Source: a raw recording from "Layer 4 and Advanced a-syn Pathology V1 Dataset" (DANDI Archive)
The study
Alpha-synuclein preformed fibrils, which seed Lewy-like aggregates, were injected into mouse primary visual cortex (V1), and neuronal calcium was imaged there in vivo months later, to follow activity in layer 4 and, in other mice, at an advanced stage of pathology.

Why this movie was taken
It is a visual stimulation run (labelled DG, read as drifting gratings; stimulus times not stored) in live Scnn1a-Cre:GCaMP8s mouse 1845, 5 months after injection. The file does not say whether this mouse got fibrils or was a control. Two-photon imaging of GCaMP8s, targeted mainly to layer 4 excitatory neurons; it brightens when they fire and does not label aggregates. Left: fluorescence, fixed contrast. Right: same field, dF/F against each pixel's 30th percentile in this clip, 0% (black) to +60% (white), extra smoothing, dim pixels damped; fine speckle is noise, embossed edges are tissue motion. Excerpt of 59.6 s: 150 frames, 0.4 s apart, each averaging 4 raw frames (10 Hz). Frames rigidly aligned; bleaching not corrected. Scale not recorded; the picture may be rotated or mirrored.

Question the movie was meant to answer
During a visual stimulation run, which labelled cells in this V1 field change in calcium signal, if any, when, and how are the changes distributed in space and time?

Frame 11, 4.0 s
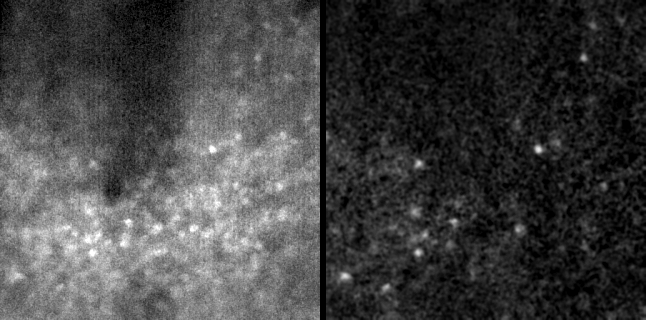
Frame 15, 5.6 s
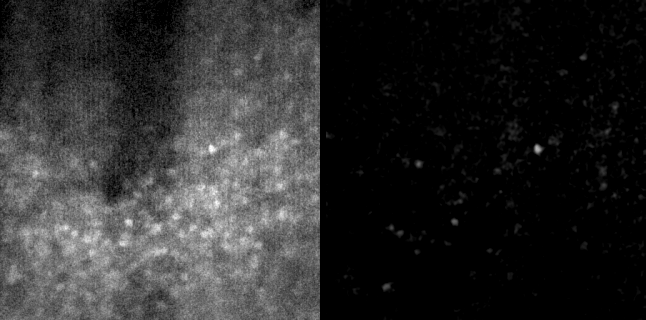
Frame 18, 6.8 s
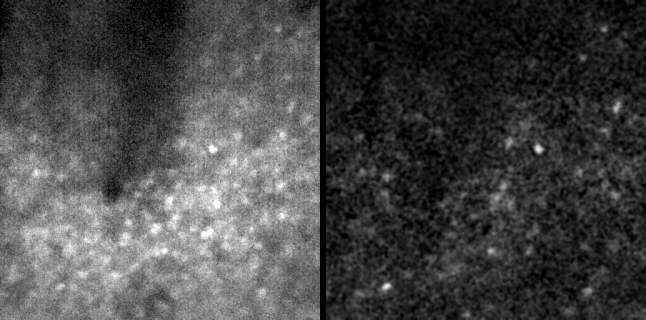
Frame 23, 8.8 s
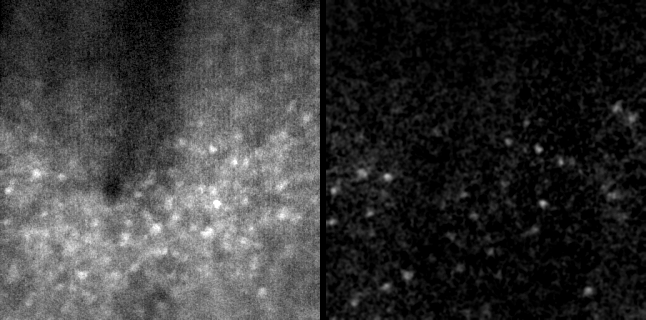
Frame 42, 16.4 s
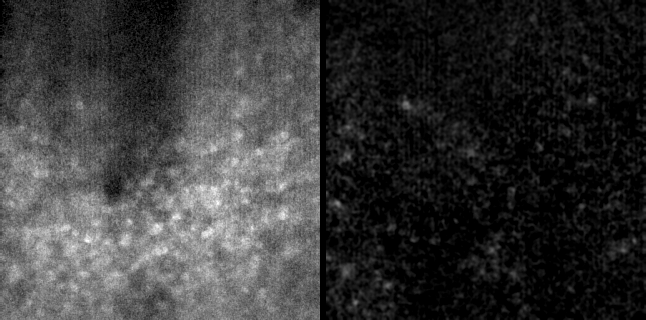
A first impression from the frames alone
Layer 4 ensembles return in a repeating order about every 21-24 s. Seen: similar scattered sets reappear, and from about 18 s they pass in the same order (diagonal, then mid-field, then arc). The notes count 21 of 30 cells active at 17.6-20.8 s active again at 41.6-44.8 s, against about five expected by chance. Individual lags vary from about 20 to 24 s, so the clock is loose or the membership shifts. The background gives no stimulus times, so it does not explain the cycle. Inference: a repeating grating sequence, a slow intrinsic or arousal rhythm, or cyclic depth motion could each produce it.

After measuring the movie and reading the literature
Two groups of visual neurons slowly take turns
In one minute of recording from a mouse's visual cortex, two intermixed groups of cells took turns being bright, for about 11-13 seconds each in the last two thirds of the clip, but only about two slow rounds were seen, none of five other recordings showed them, and without a stimulus record or depth check the cause is unknown.

Three tests would settle the cause and none can be run here: alignment to the stimulus log, the remaining 90 s of the recording, and depth matching. What follows is therefore firm on what is seen and open on why.

Seen: in this one movie, two groups of layer 4 spots alternate. Spots that changed by more than 15% between states in the first slow cycle kept their direction in the second in 67 of 68 cases, and 54 of 55 the other way round; over all spots 367 of 463 agree. The groups, defined after 18 s, also oppose each other in the untouched first 16 s (r=-0.83, against +0.47 for shuffled groups).

The reported rhythm and order are weaker. Slow states of 11-13 s make about two rounds, and before 14 s the same groups alternate at about 5 s. The return near 21 s is marginal against surrogates (p=0.047), and 0 of 5 other movies show it. Most of the order is the two-state split; finer order is evident in one group only.

The simplest cause is tuned cells following gratings. A 4.0 s brightness period appears in 5 of 5 grating movies and not in the one spontaneous movie, suggesting a stimulus step. But cells follow it weakly here, state crossings are not locked to it, and the return falls between five and six steps. I give this 42%, and a slow internal or behavioural state 30%.

Depth motion keeps 23%. Dark-landmark contrast and a shadow-edge measure covary with the cycle, only 65 of 463 spots look stable, and distant texture is slightly more alike within a state (0.944-0.949) than between (0.918-0.931). Against it, that loss is small, landmark positions barely follow the cycle, and in two of three brightness dips the active group fell and recovered within its state, as firing would.

Averaging to 0.4 s cannot create such long states; the short excerpt can make two rounds look rhythmic. A filter effect explains antiphase neighbours but not the raw-fluorescence counts.

The record gives no stimulus times or treatment and the source paper was not found. The nearest paper opened shows that layer 4 cells respond widely to gratings (PMC7092962); a slow-sequence study did not find such sequences in visual cortex (PMC10781645). What is left as new is small: one movie's two-group alternation, cause unknown.

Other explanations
1. Slow internal or behavioural-state alternation (about 30%). For: plateaus outlast 4 s steps, irregular timing, weak 4 s modulation, absent from the other runs. Against: mean brightness barely differs between states (773, 787, 766, 763 raw units in A1, B1, A2, B2), unlike a common arousal rise; no pupil or running record; only one noisy spontaneous control.
2. Slow depth motion (about 23%). For: dark-spot contrast and a shadow-edge measure covary with the main activity component (r=-0.53, -0.70), the edge measure with 0.68 of its variance at 24 s; dark, cell-poor pixels are more alike within a state than between (about 0.81-0.87 against 0.64-0.73); far from switching spots texture is still slightly more alike within a state (0.944, 0.949) than between (0.918-0.931); only 65 of 463 spots look stable across states. Against: that far-texture loss is small; residual shifts are unrelated to the cycle (r at most 0.07); dark spot position is unrelated (r=-0.07, -0.06) and the edge moves little (183.6, 183.7, 183.6, 184.4 px; r=0.25); the within-state dips above. None of these is a direct depth test.
3. Chance resemblance of slow drift as the whole story (about 5%). For: two cycles, p=0.047, one movie of six. Against: 67 of 68 sign agreement and the held-out first 16 s. Chance timing of the return is much more plausible than chance membership.
4. Processing artefact (under 1%). Spots at 6-12 px appeared antiphase (-0.52) with local background subtraction but not without (-0.08): a filter effect, and it inflates counts of B-type or A-type spots in filtered traces. The raw-fluorescence count (67 of 68) does not use that filter. The dF/F panel was not used for measurement. Averaging 4 raw frames blurs events below 0.4 s but cannot make 11-13 s plateaus; rigid alignment was at most 2 px. The 59.6 s excerpt (600 of 1,505 frames) can make two rounds look like a rhythm, and this has to be allowed for.

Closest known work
Nearest, opened (passages only): PMC7092962, two-photon imaging by depth in mouse V1; about 90% of layer 4 cells respond to drifting gratings, mean preferred response about 29% dF/F. Same: grating-responsive layer 4 cells. Differs: known stimulus times, long blanks; the passages read show no slow recurrence.
Opened (passages only): PMC10781645, minute-scale sequences in entorhinal cortex; in visual cortex ultraslow oscillations were seen but not organised into sequences (19 sessions, 3 mice). Same: slow recurring population activity. Differs: no grating run, GCaMP6m, running wheel. It argues against an intrinsic-sequence reading.
Opened for visual terms: PMC8643497, cortical dysfunction after striatal synuclein seeding; matches only in the references.
Not opened, search summaries only: PMC8376248 (recurring layer 2/3 ensembles), PMC11015011 (stimulus-activated and inactivated V1 ensembles), PMC7318612 (z-motion artefacts).
Left as new: only one movie's slow alternation of two layer 4 groups of unknown cause, which may be ordinary tuning.

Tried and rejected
Fixed clock from the start: not supported. Uniform light leak as cause of dips: for the one dip tested (38 s), the fall scales with local brightness (r=-0.92), so not additive. State changes locked to a 4 s grid: suggestive by eye, not significant; 4.0 s only narrowly beat other folding periods for pattern change (13.4 against up to 11.6). Lateral motion: not supported. Neighbour antiphase: filter effect. The 35-to-0 count: doubly selected, replaced by single-cycle selection. My earlier single-dip argument (22 s) was extended to three dips; one did not recover. An early-order test returned nan and was replaced by the held-out group test.

